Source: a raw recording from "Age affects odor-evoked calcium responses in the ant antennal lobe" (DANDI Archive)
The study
The authors image calcium in the antennal lobe of living clonal raider ants (Ooceraea biroi) to ask whether odour coding differs between young, nurse-like workers (about two weeks old) and older, forager-like workers (about two months old). Ants received five general odorants or two alarm pheromones, at 3% or 48% in paraffin oil, or the solvent.

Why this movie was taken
It is one recording of that collection, not chosen for what it shows, and may be uneventful. A 61-day-old worker receives 48% propionic acid, a general odorant, triggered from 2.4 to 7.4 s. GCaMP6s in Orco-positive olfactory sensory neurons reports calcium in their axons in the glomeruli (two-photon). Right antennal lobe; up is lateral, right anterior, though the picture may be rotated or mirrored. Top row: mean of 4 planes 25-70 µm deep; bottom: 4 planes 85-130 µm deep; other depths are missed. Left: fluorescence. Right: dF/F against the first 3 volumes (dark grey no change, brighter a rise, black a fall). 40 volumes, 1.21 s apart, 0 to 47.18 s; pixels 0.385 µm. Planes are aligned in x and y only: depth shifts can cause flicker or lobe-wide mottling, and bleaching slow dimming.

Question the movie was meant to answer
Does glomerular calcium change around the odour stimulus, and if so where, when and in which direction?

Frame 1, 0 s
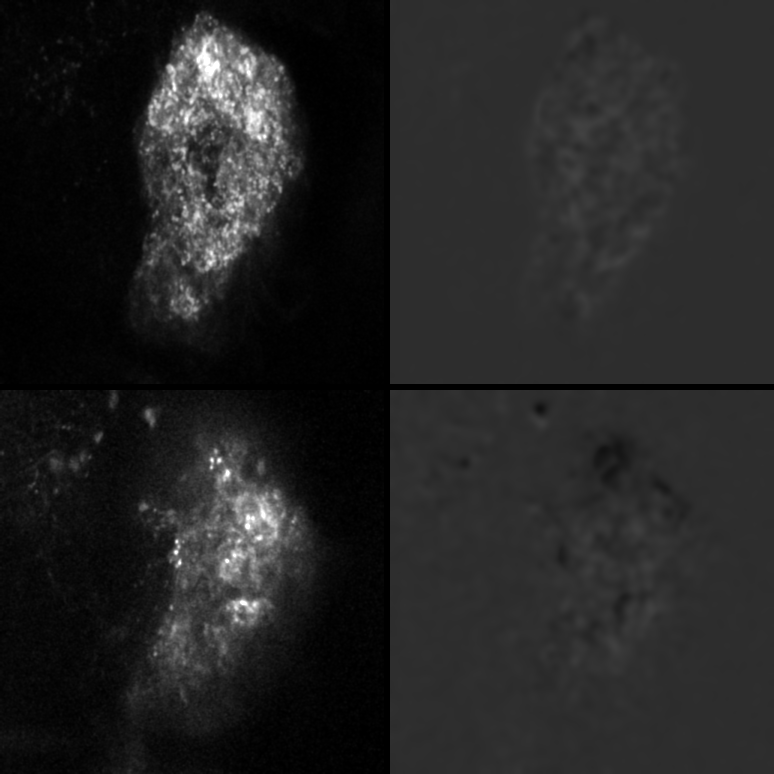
The axon terminals of olfactory sensory neurons fill this antennal lobe, and their calcium is what GCaMP6s reports. In ants, as in other insects, neurons expressing the same odorant receptor, which needs the co-receptor Orco, generally converge on the same glomerulus. Odour binding in the antenna opens the receptor channels, spikes travel to the lobe, and calcium entering the terminals triggers transmitter release onto projection neurons and local interneurons. An odour should therefore appear as a rise in particular glomeruli. Calcium can also fall: local inhibition can act on the terminals, and in flies some odours silence receptors that are active at rest and so cut basal firing [PMC5676773].

Propionic acid will test which terminals respond. In mosquitoes, carboxylic acids are sensed largely through ionotropic receptors with the co-receptor Ir8a [PMC12193925], so part of the response may go unreported. The separation may be incomplete in ants, because some Orco neurons of a jumping ant also express Ir8a [PMC11160473].

For now the terminals are at rest, before the odour. Resting GCaMP6s outlines densely packed axon terminals in the shallow planes, around a weakly labelled centre that is probably glomerulus-free core neuropil, and patchier clusters with bright puncta deeper down. The dF/F is nearly flat, as expected since this volume helps define the baseline. Its faint mottling, and the small falls at deep puncta, fit slight depth shifts better than glomerular activity.

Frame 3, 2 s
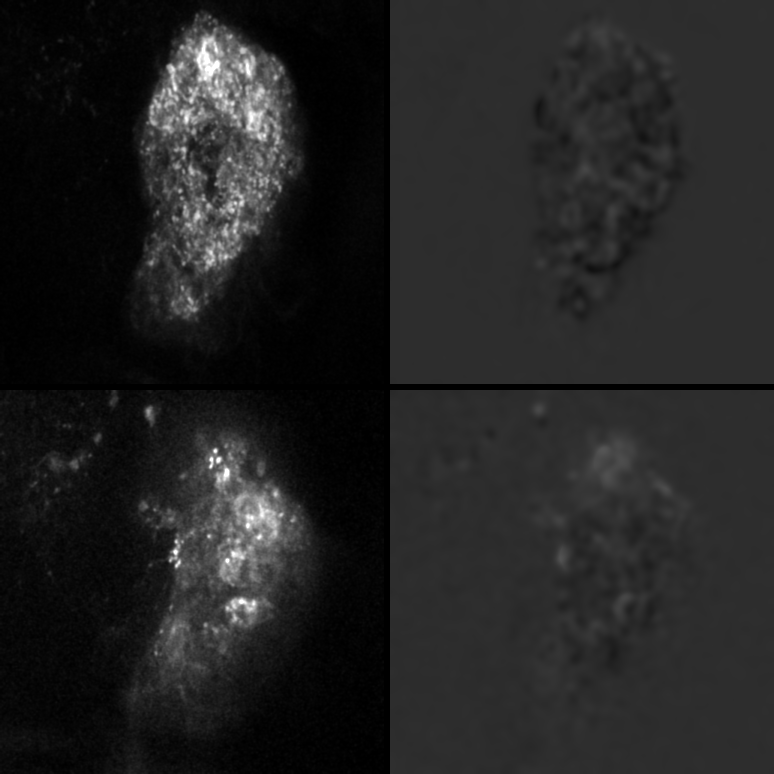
The sensory terminals still appear to be at rest, and no glomerulus shows a convincing odour response. The trigger falls at about the time of this volume, and the odour must still reach the antenna, be transduced and drive spikes to the terminals, so little response is expected yet.

The shallow terminals are already dimming, by about 3% per volume on average, before the odour can act. GCaMP6s keeps its resting pattern there while dF/F breaks into fine light and dark mottling that rearranges from volume to volume; terminals at the anterior and posterior margins drop about 10% in the last step, together with a change in fine texture that points to a small depth shift. Deeper, the lateral cluster changes from a fall to a rise of roughly 10%, but so do puncta at the lobe's edge and a labelled spot outside it. Such a shared reversal fits a shift in depth better than receptor-specific calcium entry, although a small spontaneous rise in the lateral cluster cannot be excluded.

These three volumes also define the baseline, so a fall in one must be balanced by rises in the others. This flicker and early dimming set the level a real response will have to exceed.

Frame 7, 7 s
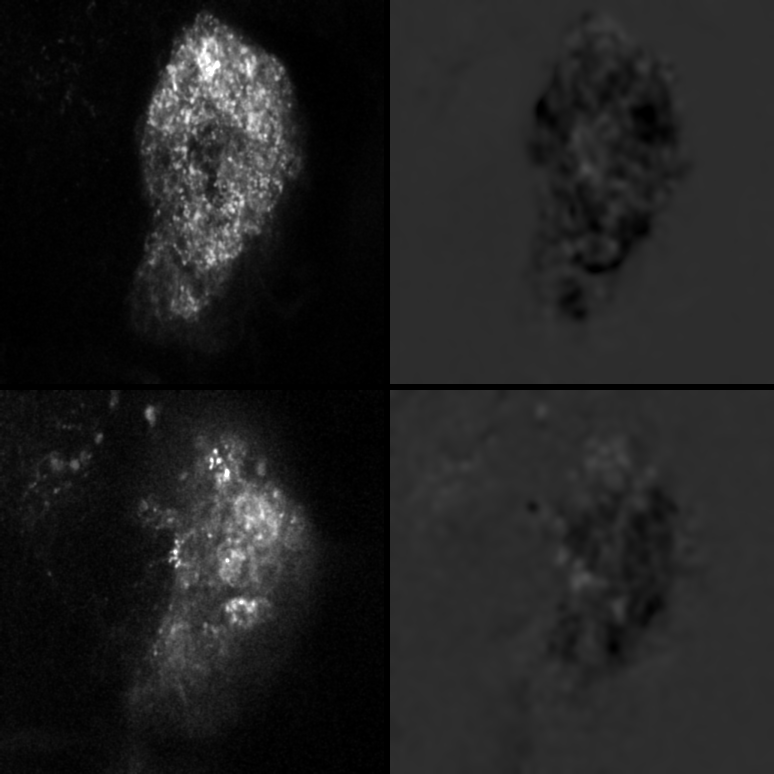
The sensory terminals show no strong excitation during the odour, but GCaMP6s falls over much of the lobe. The lobe-wide shallow fall is not timed to the odour: it continues from the first volumes and is no faster now, reaching about 10% by 7 s, while the deep planes join from about 5 s. More telling is its unevenness, because terminals at the shallow anterior margin have lost about a quarter of their signal and those at the posterior margin about a fifth, against 4% in the bright lateral terminals. Fewer spikes or presynaptic inhibition, known in other insects to limit calcium entry into these terminals, could lower calcium in chosen glomeruli like this. Depth drift is a serious alternative, because a spot outside the lobe also darkens while processes beyond it brighten slightly; bleaching may add to the general dimming.

The best candidate for odour-driven calcium entry is a small deep patch near the posterior edge, which rises at 5 s and reaches about 15% at 6 to 7 s. It is weak and adjoins puncta that were already bright, so it remains tentative.

The lateral cluster's rise was steadier than the flicker I described, but it began before the odour could act and fades by 7 s, which argues against an odour response. Recovery after odour offset would favour a real fall over bleaching.

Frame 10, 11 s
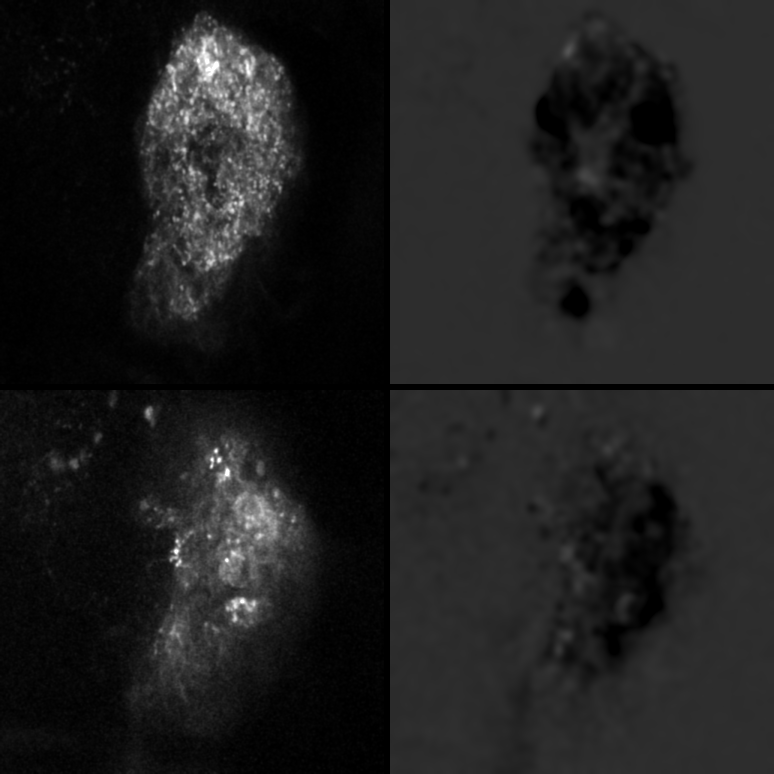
The sensory terminals' GCaMP6s signal keeps falling after the odour command ends at 7.4 s, and in the shallow planes the fall settles into discrete patches. Patches at the anterior and posterior margins, near the medial end of the main lobe and in a small, more medial cluster stay in place and deepen through 8, 10 and 11 s. The anterior patch falls fastest between 6 and 8 s, and by 11 s it is down by more than a third, against about a tenth in the bright lateral terminals, so uniform bleaching is a poor explanation. Reduced firing or presynaptic inhibition in particular glomeruli could produce this pattern, perhaps prolonged by lingering odour and slow calcium clearance.

Depth drift still contributes: the weakly labelled core brightens by about 10% at 8 to 10 s and is back near baseline at 11 s, and in that same volume the deep planes drop by about 6% in one step and the anterior band darkens sharply.

The deep posterior patch fades by 11 s. A cluster of bright puncta deep in the medial half shows a small rise from 8 s, but it is too weak, and too close to falling areas, to call excitation. The recovery that would have favoured a real fall has not begun, so the cause stays open.

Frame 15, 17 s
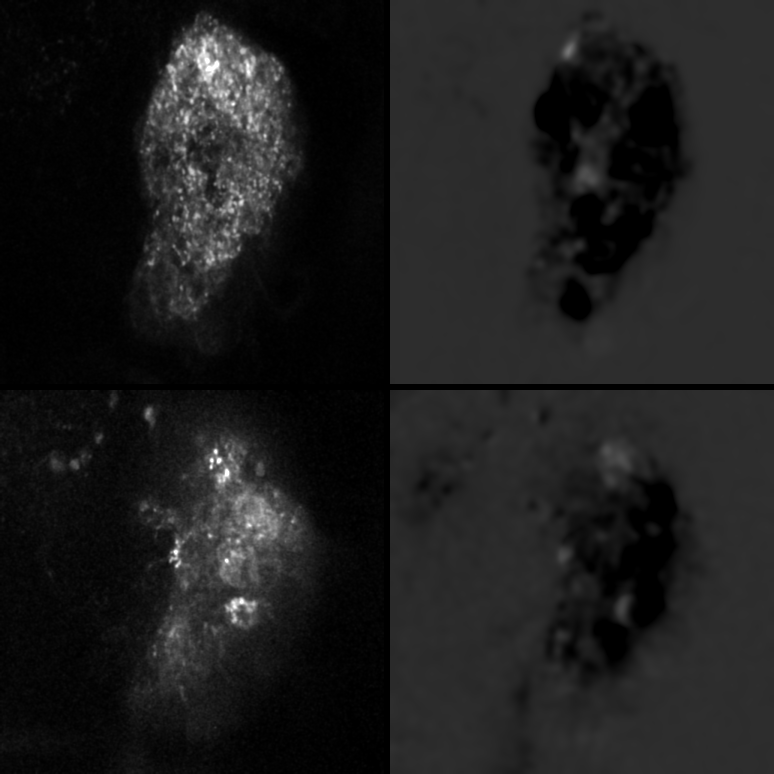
The sensory terminals show no recovery almost 10 s after the odour command ended, but the shallow fall is levelling off. Averaged over the shallow lobe, GCaMP6s has settled near three quarters of baseline since about 15 s. The anterior patch is down by almost half and no longer deepening, while the posterior patch and the small medial cluster still decline. The dF/F display reaches its floor at a 25% fall, so the black areas seem to spread and merge more evenly than the terminals actually dim. A steep fall that flattens fits steady bleaching poorly. Lasting suppression of some glomeruli or a depth shift that has slowed could explain it.

Deeper, the anterior band widens until it nearly fills that side, and the medial cluster points to drift there. Its posterior side brightens as a crescent while its anterior side falls, and its puncta change from a filled group to more of a ring, as if another section through the same glomerulus had come into view. The small rise I noted there at 11 s is therefore probably not calcium entry.

The deep lateral cluster begins a clearer rise at about 15 s that grows through 17 s. Such a late onset argues against direct odour excitation; drift or spontaneous activity could explain it. A spot on the shallow lateral edge, brightening since about 8 s, rises further and favours drift.

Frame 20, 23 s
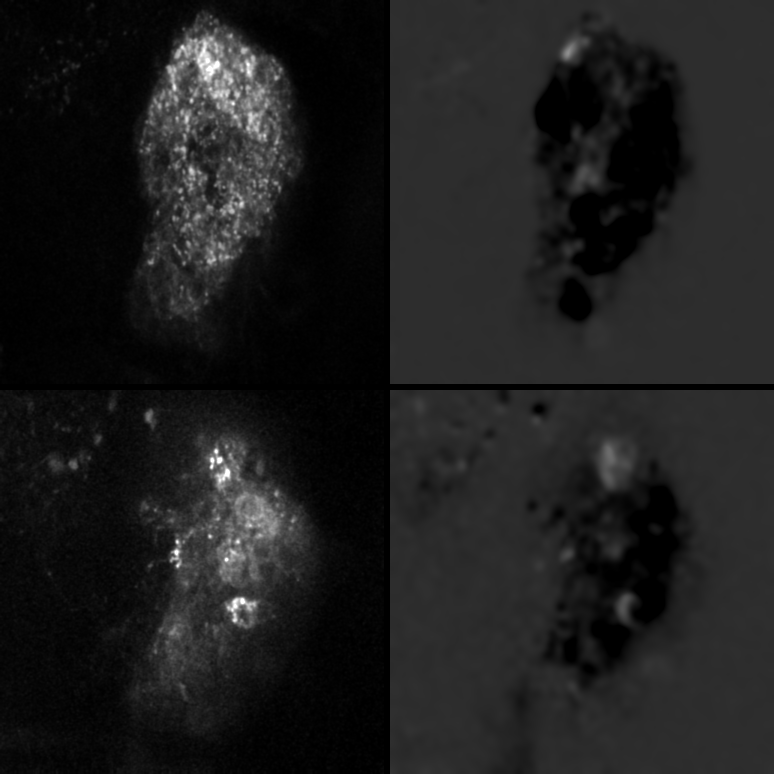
The terminals at the shallow anterior margin now begin to recover, about 16 s after the odour command ended. Their fluorescence climbs from just over half of baseline at 17 to 19 s to almost two thirds at 23 s, and the same group of bright terminals returns in place. The dF/F still shows this area black because even the recovering signal lies below the display floor. The rest of the lobe does not follow: the small medial cluster stays near half of baseline and the average is unchanged. A local return is what relief from suppression, or resumed tonic firing, would produce, and bleaching cannot produce it; a local depth change is not excluded.

The deep lateral cluster's rise strengthens until about 19 s, then holds through 23 s near 20% above baseline. It fills a rounded area the size of a glomerulus, so a sustained, spontaneous increase in its axons' firing is possible. However, its puncta also regroup, as expected if another section of the same terminals has come into view, and the medial crescent persists beside it.

At 23 s the deep falls break up slightly, with a faint brightening inside the lobe. Labelled spots outside the lobe change in the same volume, some lighter and others darker, so this is probably a depth step. The lateral rise barely changes during that step, which leaves its cause open.

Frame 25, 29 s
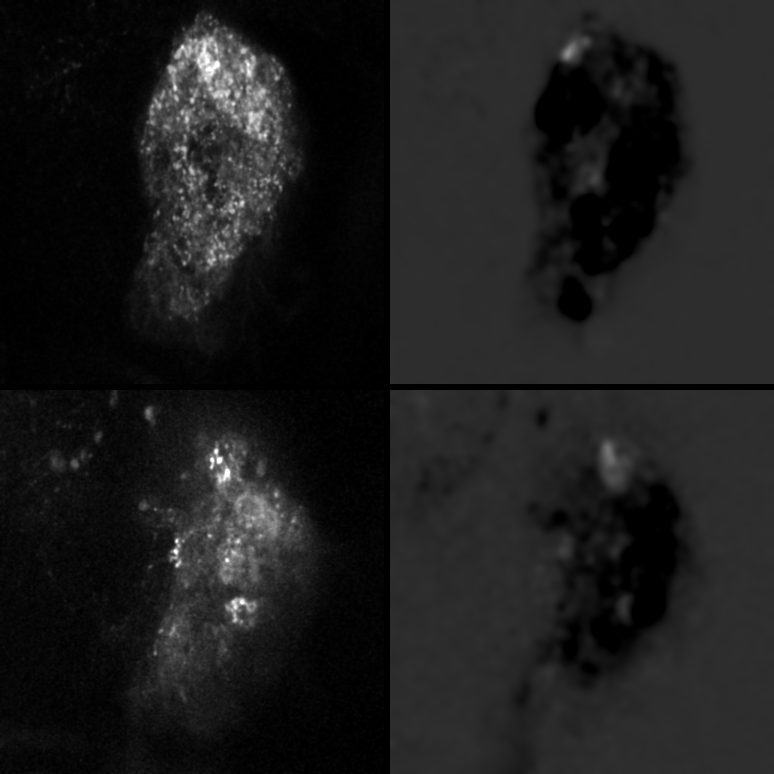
The anterior shallow terminals keep recovering, now more than 20 s after the odour command ended. Their fluorescence reaches about three quarters of baseline by 29 s, level with the lobe average, so the extra loss that marked this patch is gone. The posterior patch follows more slowly, from just under 60% to about 63%. Elsewhere the shallow falls persist, the small medial cluster stays below half of baseline, and the spot on the lateral edge stays bright. Two patches recovering in place at their own speeds, while their neighbours do not, fits a slow return of calcium in particular glomeruli better than bleaching or drift of the whole lobe. The deep falls show no such return; by 27 to 29 s the anterior band is again nearly continuous, which supports my reading of a depth step at 23 s.

The deep lateral cluster's rise, a filled round area through 25 s, contracts by 27 s to a posterior streak with a weaker patch beside it. The medial crescent, strongest at 23 to 24 s, dims and narrows over the same period, and a labelled spot outside the lobe changes too. Separate glomeruli could change firing together, but this shared reshaping is better explained by another small depth shift. It weakens the case for sustained spontaneous firing in the lateral axons, although some calcium rise there cannot be excluded.

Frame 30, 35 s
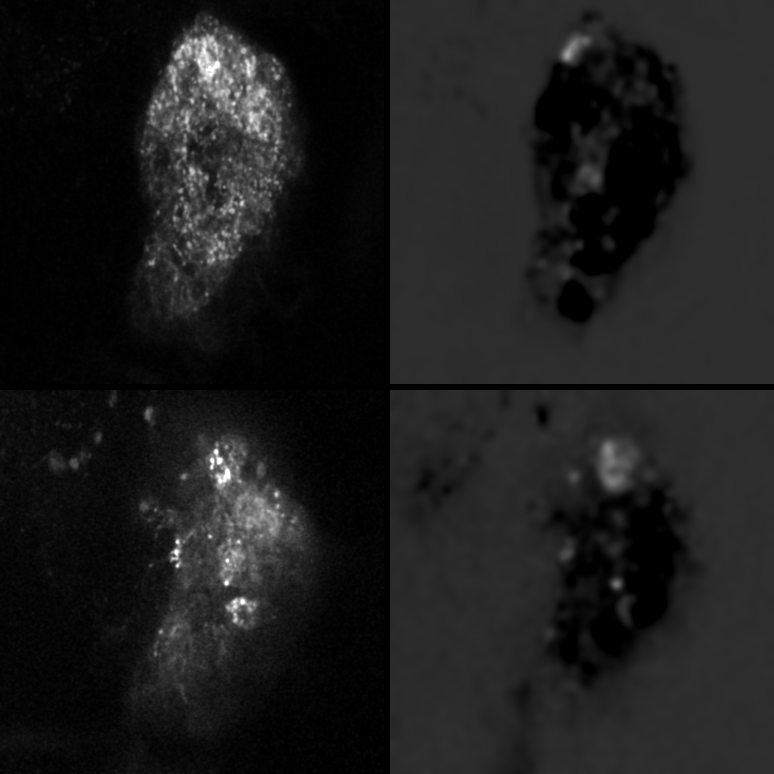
The shallow anterior terminals hold their partial recovery about 28 s after the odour command ended, and the posterior patch is still climbing, to about 68% of baseline at 35 s. The shallow average stays near three quarters of baseline, because other glomeruli, including those in the middle of the anterior side, dim a little further while these two return. Deeper falls spread into the posterior half without any return, so drift with some bleaching remains the simplest account there.

Several deep structures change together at about 30 s and then largely hold. The lateral cluster's rise refills its round, glomerulus-sized area, undoing the earlier contraction, while the medial crescent sharpens. A bright punctum, probably an axonal swelling, appears just lateral to the crescent in both fluorescence and dF/F. One terminal could have gained calcium, but its arrival alongside changes in separate clusters favours another depth step. A faint spot posterior to the lateral cluster emerges more gradually from 33 s.

The lateral cluster's repeated return leaves some sustained spontaneous firing possible, but its rises are not timed to the odour.

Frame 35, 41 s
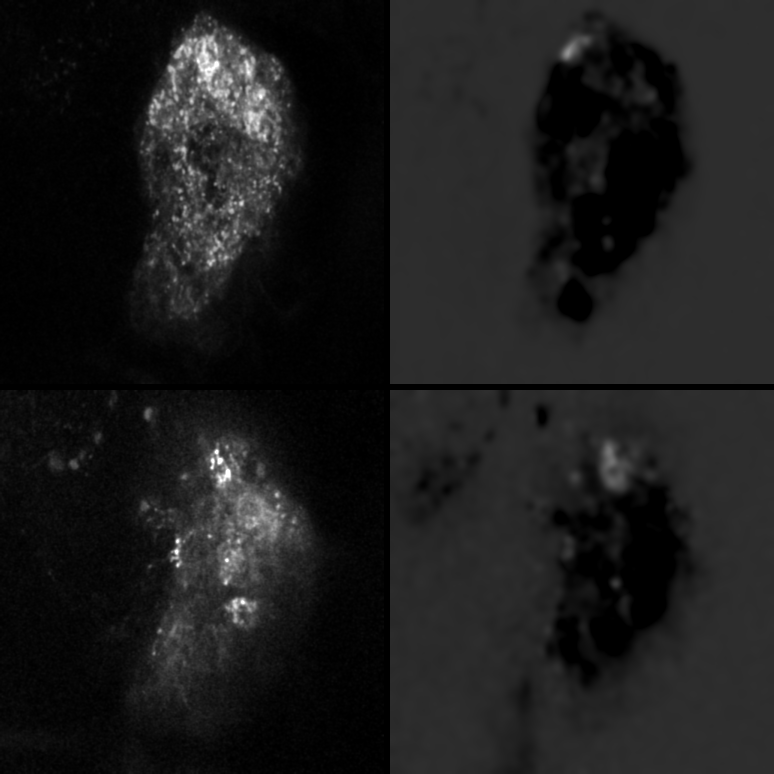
The posterior shallow patch catches up about 34 s after the odour command ended. By 40 to 41 s its fluorescence is back to about three quarters of baseline, close to that of the anterior patch, whose dF/F now lightens slightly. Both had fallen to just over half, so these terminals have regained roughly half of their loss and no longer stand out against the general dimming. Other shallow falls persist or join a little further on the medial side, the faint island in the core dims and the lateral-edge spot stays bright. The remaining broad loss therefore fits bleaching and drift, whereas the two recovering patches are better candidates for slow relief from suppression.

The deep lateral cluster is still raised, but from 38 s its round patch narrows to a posterior streak with a medial lobe, much as it did at 27 to 29 s. The isolated punctum and the medial crescent weaken more gradually and are clearly fainter by 41 s, and the medial cluster's ring of puncta looks more filled. These structures probably belong to separate glomeruli, so their reshaping together again points to a shift in depth. Because the deep falls do not ease with it, a simple return to the starting depth is unlikely. Some spontaneous calcium rise in the lateral axons remains possible.

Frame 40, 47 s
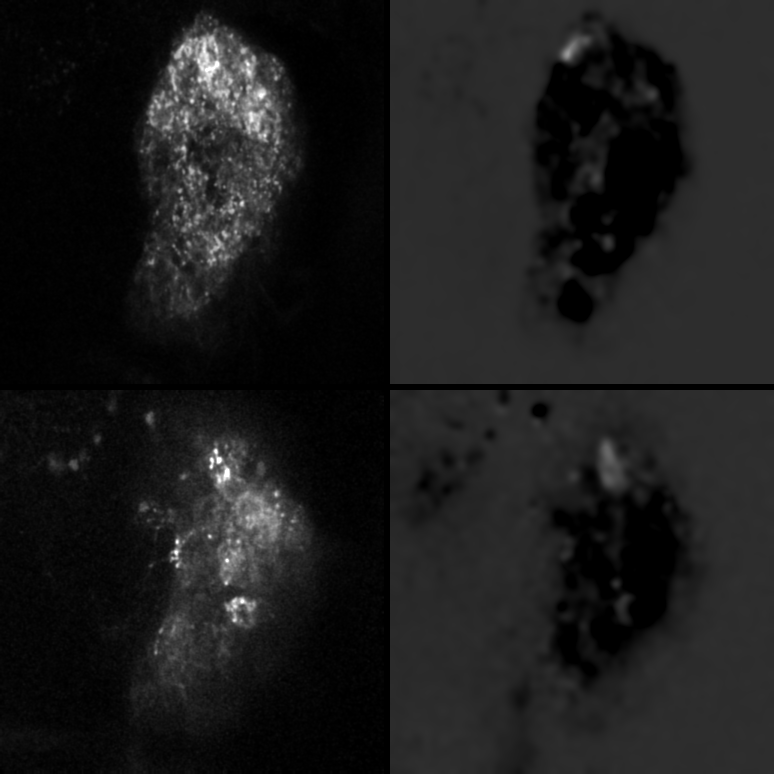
The sensory terminals end the recording with a mixed picture, almost 40 s after the odour command ended. The anterior and posterior shallow patches hold their partial recovery near three quarters of baseline, the small medial cluster stays below half, and the lateral-edge spot stays bright. Deeper, the lateral cluster's rise fills out slightly at 42 to 44 s, then narrows again to a posterior streak. The medial crescent, faint at 41 s, returns by 42 s and persists to the end, so its weakening was only temporary. A labelled spot outside the lobe also changes shape at 47 s, as further small shifts in depth would produce.

Across the movie, no glomerulus shows convincing excitation by propionic acid, although in another recording 3-hexanone raised calcium strongly in this ant's deep glomeruli. The better candidate response is a fall: the anterior patch dimmed fastest late in the odour and then recovered in place. A second propionic acid trial in this ant shows the same patch falling from a flat baseline after odour onset and recovering fully, whereas with 3-hexanone it only drifts down. Odour-linked suppression is therefore likely there, but without a solvent trial a depth change is not excluded. Orco-independent neurons, unsampled depths or small responses hidden by drift could also have been missed.

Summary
Olfactory sensory neurons carry odour signals from the antenna to the antennal lobe, where those sharing a receptor generally converge on one glomerulus. Spikes admit calcium into their terminals, driving transmitter release, and GCaMP6s reports that calcium. At 0 to 2 s the terminals appeared to be at rest, though the shallow ones were already dimming by about 3% per volume. During the odour command (2.4 to 7.4 s) no strong excitation appeared; one small deep posterior patch rose by about 15% at 6 to 7 s and faded by 11 s. The shallow lobe fell to about three quarters of baseline by 15 to 17 s and then levelled off. Patches at its anterior and posterior margins fell much further, to just over half at 17 to 21 s, and then recovered to about three quarters, the anterior one by 29 s and the posterior one by 41 s. Other areas, including most of the deep planes, did not recover. A deep lateral cluster rose clearly from about 15 s and stayed raised while changing shape, and a medial crescent came and went; shared reshaping of separate structures points to depth drift.

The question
The movie answers this partly. It shows no convincing excitation by propionic acid: the deep posterior patch is weak, brief, next to bright puncta, and absent in a second propionic acid trial of this ant. In a 3-hexanone trial of the same ant, deep glomeruli rose strongly (up to about 50%, peaking near 10 s), so this lobe can report excitation. The best candidate response is a fall in shallow anterior terminals, fastest at 6 to 8 s and deepest at 17 to 19 s. The second propionic acid trial repeats it from a flat baseline, starting after odour onset, with full recovery; with 3-hexanone the same area only declines slowly. Bleaching cannot produce such recovery. In this movie, however, the area had already dropped about 10% as the trigger came, no solvent trial was compared, and depth is uncorrected, so suppression is likely but not proven. The lobe-wide fall is not timed to the odour and fits drift and bleaching. Orco-independent neurons and unsampled depths go unreported.

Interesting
The anterior and posterior shallow patches lose almost half of their signal and regain about half of that loss, outlasting the odour by many seconds. In flies, some odours inhibit receptors that are active at rest and so cut basal firing [PMC5676773]; presynaptic inhibition, or lingering acid, could also contribute. Confidence is moderate for the anterior patch and lower for the posterior. Solvent trials, a calcium-independent red marker and blocking GABA receptors would separate these causes.

The deep lateral cluster stays raised from about 15 s over a glomerulus-sized area. Its axons might fire spontaneously, but confidence is low: its puncta regroup, and similar early and late rises occur there with 3-hexanone. Three-dimensional registration and longer baselines would test this.

In the medial cluster, bright puncta surround a dimmer centre from about 17 s. Orco-positive terminals may concentrate at the glomerular rim, as sensory axons do in most honeybee glomeruli [PMC3807565], leaving the core to other neurites. I am fairly sure of the ring but not of its cause. High-resolution stacks with a synaptic counterstain and labelled projection neurons would test this.

